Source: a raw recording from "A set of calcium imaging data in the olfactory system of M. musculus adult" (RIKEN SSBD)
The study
Two-photon calcium imaging at several stages of the olfactory system in living adult mice, comparing activity during nasal airflow (natural breathing, artificial sniffing or continuous flow) and during odors at several dilutions.

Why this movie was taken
It is one trial of a concentration series with 'Hex' (hexanoic acid or hexanal) and butyric acid; this trial is Hex 1:300, read from a file label. The mouse is tracheotomized, with artificial sniffing at one cycle per 0.6 s (inferred). GCaMP3 reports calcium in olfactory bulb mitral/tufted cells, inferred to be dendrites in glomeruli. Both panels show the same 497 x 24 µm strip, 0.66 µm per pixel. Top, gray: fluorescence. Bottom: dF/F against the 48-53 s mean, black no change, red to yellow to white increase, blue to cyan decrease. There are 208 frames, 0.106 s apart, each averaging 3 scans, covering 48.0-69.8 s of a 73 s recording. Odor onset is not recorded; about 55 s is inferred from sampled trials of the series. No odor or sniff trace, and no motion or bleaching correction; slow drift or movement can mimic signal.

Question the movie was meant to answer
Does calcium in this strip change during the odor trial, and if so where, when and in which direction, and does it follow the sniff cycle?

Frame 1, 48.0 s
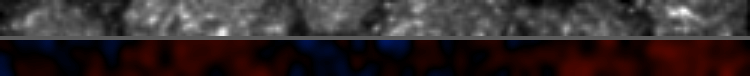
The mitral and tufted cells of this olfactory bulb are near their pre-odor baseline, with only weak calcium differences among their dendritic tufts. GCaMP3 fluorescence outlines roughly five or six textured patches, tens of micrometres to about 100 µm across, separated by dimmer gaps. These are probably glomeruli, their texture coming from labelled dendrites and the gaps from unlabelled periglomerular cells and other tissue.

In the mouse bulb, each glomerulus typically collects axons from sensory neurons expressing one odorant receptor type. Those axons release glutamate onto mitral and tufted dendrites, while local interneurons inhibit both sides of the synapse. Excitation lets calcium into the tuft and brightens GCaMP3; inhibition that lowers ongoing activity can dim it. Airflow alone can also drive sensory neurons, so the artificial sniff may impose a rhythm before any odor arrives. The trial asks which glomeruli the Hex stimulus recruits or suppresses beyond that rhythm.

Now dF/F is slightly positive across several patches, most evenly in those toward one end, and slightly negative around the small central patch. Bright resting spots do not stand out in dF/F, so they probably reflect dense dendrites or strong expression rather than current activity. One frame cannot separate sniff-locked calcium from noise, drift or movement.

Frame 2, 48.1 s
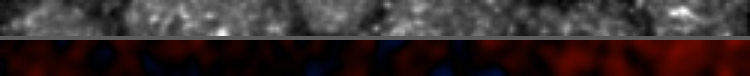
The tufts stay near their pre-odor baseline, and no glomerulus shows a clear calcium event in this tenth of a second. The patches toward one end keep their slightly positive dF/F. Elsewhere, the weak signals reshuffle: the broad patch on the other side of the central one slips back toward zero, and the negative areas around the central patch break up and shift. Changes this small and scattered are probably mostly noise.

The signal that persists at the one end is more likely to be something shared across neighbouring tufts, but two frames cannot identify it. GCaMP3 typically decays over hundreds of milliseconds, so residual calcium from an earlier sniff could last this long. Bleaching or slow drift could also leave these early frames above the 48-53 s mean. The resting bright spots hold their place, so a sideways tissue shift is unlikely here. The interval covers only about a sixth of the inferred sniff cycle, too little to show a rhythm.

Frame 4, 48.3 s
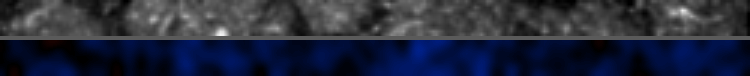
Nearly all the tufts in the strip lose fluorescence together, going from at or slightly above baseline to about 3-8% below it within about 0.2 s. The fall begins in every patch by 48.2 s and is largest in the patch at the far end. That patch crosses baseline late only because it starts from the highest level. This is well before the inferred odor onset, so it is unlikely to be a Hex response.

One reading is the falling phase of a sniff-driven calcium rise: sensory input pauses, local inhibition may help, and the tufts clear calcium. GCaMP3 can follow such a small, quick drop; in beating heart cells its fluorescence decays in about 0.2 s (PMC4630588). A slight focus shift from breathing or pulse is the main alternative. The fine bright spots and the curved process beside the central patch keep nearly the same relative brightness, so the frames give that little support. The quick reversal argues against bleaching or slow drift as the main cause of the earlier positive end. A sniff rhythm would require this fall to recur about every 0.6 s.

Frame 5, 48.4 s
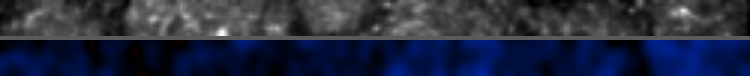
The tufts no longer fall together: one begins to recover while others keep dimming. The large patch holding the brightest compact spot turns back toward baseline. The small central patch and the broad patch beside it have only levelled off. The end patch with the bright elongated process drops to about 10% below baseline, and the patch beside it and the outer patch at the opposite end also go on falling. All these changes are still small.

A sniff-driven decline could end at different times in different glomeruli, since their sensory inputs differ in airflow sensitivity and timing. The end patch's bright process, its tail and the neuropil around it dim almost in proportion, and the curved process beside the central patch keeps its contrast. Whole tufts are therefore losing signal, as expected for falling calcium. A depth shift or tilt would more often dim some structures while sharpening others, although a small one cannot be excluded. Less than one inferred sniff cycle has passed, so no rhythm can be claimed.

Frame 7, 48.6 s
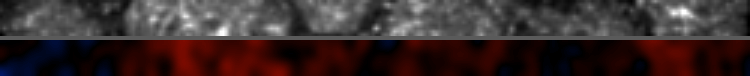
Sniff-linked excitation is probably returning to the tufts, in a glomerulus-by-glomerulus order. The large patch with the brightest compact spot rises above baseline first, at 48.5 s, while its neighbours are still near or below it. By 48.6 s the small central patch, the broad patch beside it and the far end patch with the bright process have turned positive too. That end patch swings from its deepest dip to a clear rise in about 0.2 s, whereas the outer patch at the opposite end has only begun to recover and is still below baseline.

The first rise fills one patch and stops near its border, as expected if one glomerulus's sensory axons drive its mitral and tufted dendrites together. This supports calcium over movement, since the main bright spots also keep their places and a tilt would not be expected to follow a glomerular border. A small focus change could still contribute. The fall and rise fit one 0.6 s cycle before the inferred odor onset, but a rhythm needs repetition.

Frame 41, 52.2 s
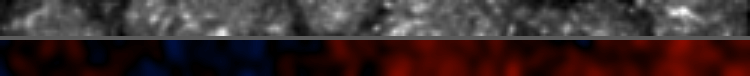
The tufts remain in the same pre-odor state, and their rise and fall is a steady rhythm of about 0.6 s, most simply explained by airflow driving sensory axons at each artificial sniff. It repeats cycle after cycle from 48.6 s, with no lasting change in level. In sensory axons, about half of glomeruli have been found to respond to airflow, with amplitudes that differ between them (PMC13116878). Here the far end tuft swings most, by about 9% either way, the broad patch beside the centre by 6-7%, and the two large patches and the centre by about 4%.

The order is largely conserved. The large patch with the brightest compact spot tends to lead slightly, the broad and far end patches follow, and the outer large patch and the central one trail by about 0.06 s. At 52.2 s the large patch is below baseline because its average level has sunk a little; it still rises within the cycle.

The swing nearly vanishes in a dark gap between glomeruli, and its timing steps abruptly at borders. The tissue shifts sideways hardly at all. Focus movement could still add to the swing, but it is unlikely to be its main source.

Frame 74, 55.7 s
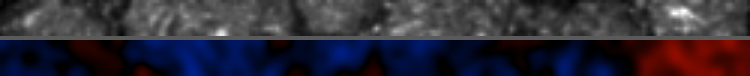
The glomerulus at the far end, the one with the bright process, has separated from its neighbours: its mitral and tufted tufts now probably receive strong sniff-timed odor input while most others sit below baseline. All patches kept their 0.6 s rhythm until about 55 s, with far end crests near 10%. The next crest, at 55.3 s, doubles to about 24%; the signal is back near zero by 55.6 s and climbs again at 55.7 s, one sniff later. The rise fills the tuft, dim neuropil included, and largely stops at its border, as expected if sensory axons of one receptor type drive it. The structures keep their places, so movement alone explains this patch poorly.

Elsewhere the tufts move the other way at the same time. The large patch with the brightest spot and the central patch slide to 7-8% below baseline from about 55 s, and their rhythm weakens. The broad patch beside the centre also loses its positive crests. Average levels had been nearly flat, so bleaching or slow drift is an unlikely cause. Interneuron inhibition could do this, or Hex could reduce the sensory drive that airflow had supplied; in other mouse bulbs, suppressed mitral and tufted calcium nearly always accompanies reduced glutamate input (PMC8059884). The timing suits the inferred odor onset near 55 s, so a Hex response is probable.

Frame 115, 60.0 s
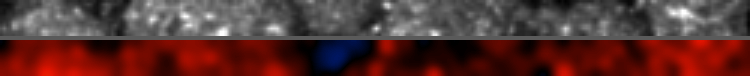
Hex recruitment has probably spread from the far end glomerulus to most of the strip, in steps. The broad glomerulus beside the centre and the patch between it and the far end join at 55.9 s and reach about 26-29% at 57.1-57.2 s. The outer large glomerulus climbs from about 56.5 s, and the one with the brightest spot rises gradually from about 58 s. By 59-60 s the early responders have weakened, while the two large patches stay positive through the whole sniff cycle. Adaptation in one group and slowly building input in the other could produce this; both patterns occur in glutamate input to mitral and tufted cells (PMC8059884).

Timing changes as well. The far end keeps its place in the sniff cycle, peaking at 56.4 and 57.1 s with crests near 29%. From about 56.5 s the broad glomerulus and the patch between shift later by about 0.07-0.1 s, so the far end now leads most of the strip. A change of sniff phase within a glomerulus is hard to obtain from movement or drift.

Only the small central glomerulus stays below baseline almost throughout, with its rhythm weakened. The dip fills the glomerulus and ends at its border, while compact spots in the adjoining gap brighten with the broad glomerulus. Odor suppression therefore fits better than a focus shift. The mixed directions also rule out uniform bleaching.

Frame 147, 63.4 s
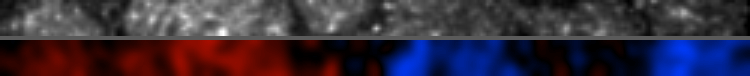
The glomeruli switch state at about 61 s and split into opposing groups. The large glomerulus with the brightest spot jumps from 9% to 24% between 60.9 and 61.1 s, peaks near 43% at 62.4 s and falls to about 12% by 63.4 s. Its outer neighbour peaks earlier, at about 34% at 61.4 s, with sniff crests still visible on the decline. The patch beside the far end has a second surge, to about 33% at 61.9 s.

The far end glomerulus, earlier the first and one of the most strongly driven, has its last positive crest at 61.3 s and then stays below baseline, down to -20% at 62.2 and 62.7 s. It still swings with every sniff, so sniff-timed input continues on a suppressed level. The broad glomerulus sinks below baseline from 62.7 s. The central one does the reverse: its dip ends at about 61.2 s and it overshoots to about 15% at 61.9 s, with an oblique inner process brightest.

In butyric acid trials of the same field, the central glomerulus's strong response collapses at about the same time, so odor probably ends near 61 s. The late surge could then be partly an off-response, and the suppression an after-effect of odor through adaptation, inhibition or reduced input. Opposite changes bounded by glomeruli rule out uniform bleaching and make a focus shift an unlikely common cause.

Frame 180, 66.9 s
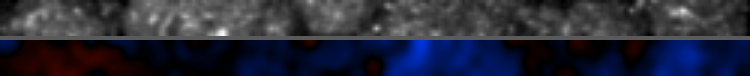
The sustained excitation in the two large glomeruli opposite the far end has subsided, leaving mostly sniff-timed calcium swings around baseline. The one with the brightest spot still crests at about 17% and the outer one at about 11% near 64.2-64.3 s, and both average close to zero by about 65 s. At 66.3-66.4 s their tufts are near or below baseline, and they turn positive by 66.6 s. The outer one stays positive longest, to 66.9 s, in keeping with the later sniff timing it had before odor.

The central glomerulus has a separate, brief event: it climbs to about 17% at 63.7-63.8 s and fades over the next second. An oblique process inside it brightens most, so one or a few dendrites may have burst.

The far end glomerulus has partly recovered: it still dips to about -16% at 66.3 s, but it rises just above baseline at 66.6 s before falling again. These troughs come about 3.0 s, or five sniffs, after those at 63.3-63.4 s, and intervening ones keep the same spacing. The patch beside it swings nearly in step.

Only the broad glomerulus next to the centre stays below baseline at every phase, deepest near its central edge. Its rhythm persists on the lowered level, and the loss covers nearly all of this glomerulus while neighbours return to baseline, so lasting inhibition or reduced input is more likely than bleaching.

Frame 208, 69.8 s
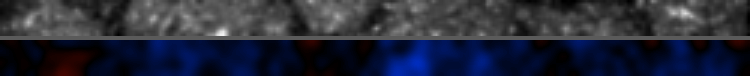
The glomeruli have mostly lost their odor-period differences and returned to a shared rhythm, probably sniff-timed input to the mitral and tufted tufts. Nearly all dim by 69.3-69.4 s. The outer large glomerulus, the central one and the far end one turn positive by 69.6 s, and the far end falls below baseline again by 69.8 s. The trough comes about 3.0 s, or five sniffs, after the one at 66.3 s. The far end now crests at about 7%, so its earlier suppression was largely reversible.

The central glomerulus shows one more brief event, reaching about 12-13% at 67.9-68.0 s. The same oblique process brightens most, which again suggests a burst in one or a few dendrites.

The large glomerulus with the brightest spot is slightly low by the end; lost excitation or bleaching could explain that. The broad glomerulus remains below baseline throughout, deepest near its central edge, though its crests come closer to baseline than before. Slow recovery from odor-linked inhibition or reduced input would fit.

The far end's fall of about 11 percentage points within 0.2 s is quick but within reach of GCaMP3, whose fluorescence decays in about 0.2 s in beating heart cells (PMC4630588). The curved process in the broad glomerulus has no consistent gain in contrast at the trough. Focus movement may add a little, but the rhythm does not need it.

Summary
Sensory axons excite mitral and tufted dendrites within glomeruli, while interneurons and adaptation can limit that drive. Calcium entry brightens GCaMP3. From 48.0 s to about 55 s, every glomerulus swung around a nearly flat level every 0.6 s, by about 4-9% either way, probably driven by sniffing. Hex then recruited them in steps. The far end glomerulus doubled its pulses at 55.3 s. The broad glomerulus beside the centre and the patch between these two joined at 55.9 s and peaked near 57.1 s. The outer large glomerulus rose from about 56.5 s to about 34% at 61.4 s. The large one with the brightest spot rose from about 58 s, jumped at 61.0 s and reached about 43% at 62.4 s, the strongest response. The small central glomerulus was suppressed from 55 to 61 s and then rebounded. The far end fell below baseline after 61.3 s and the broad glomerulus after 62.7 s. The large glomeruli were near baseline by about 65 s and the far end largely recovered, but the broad one stayed low to 69.8 s.

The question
Yes. Calcium changes in both directions, glomerulus by glomerulus, and follows a regular 0.6 s cycle matching the inferred sniff. No sniff trace exists to confirm the phase. The switches near 55 and 61 s probably mark odor on and off: in butyric acid trials of the same field, the central glomerulus is strongly excited over just this interval. The Hex 1:8100 trial repeats the main sequence. Movement is a poor main cause. Sideways shift is negligible, swing size and timing step at glomerular borders, and in butyric acid trials the far end's rhythm disappears while its neighbours keep theirs. Small focus changes cannot be excluded. Bleaching cannot explain the reversals. Odor times remain inferred and no blank trial was available, so odor causation is strongly supported, not proven.

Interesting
1. During odor the broad glomerulus and the patch between shift about 0.07-0.1 s later in the sniff cycle, while the far end keeps its phase. The same shift occurs at Hex 1:8100. Odor may thus be reported by timing as well as strength. Confidence is good for the shift and low for its cause. A sniff trace, faster imaging and continuous-flow trials would test it.

2. The far end glomerulus switches from strong pulses to suppression near 61 s, as a large glomerulus surges and the central one rebounds. Off-responses, adaptation or released inhibition could link these. In other mouse bulbs, suppressed mitral and tufted calcium nearly always accompanies reduced glutamate input (PMC8059884). Confidence is high for the switch and low for its cause. Varying odor duration, imaging glutamate and blocking GABA receptors would separate these.

3. Suppression depends on the odor: the central glomerulus dips with Hex but is strongly excited by butyric acid, whereas the broad one is first excited by Hex and suppressed by butyric acid. This argues against fixed local artefacts. Confidence is high within these trials. Blank trials and repeats in other mice would test it.

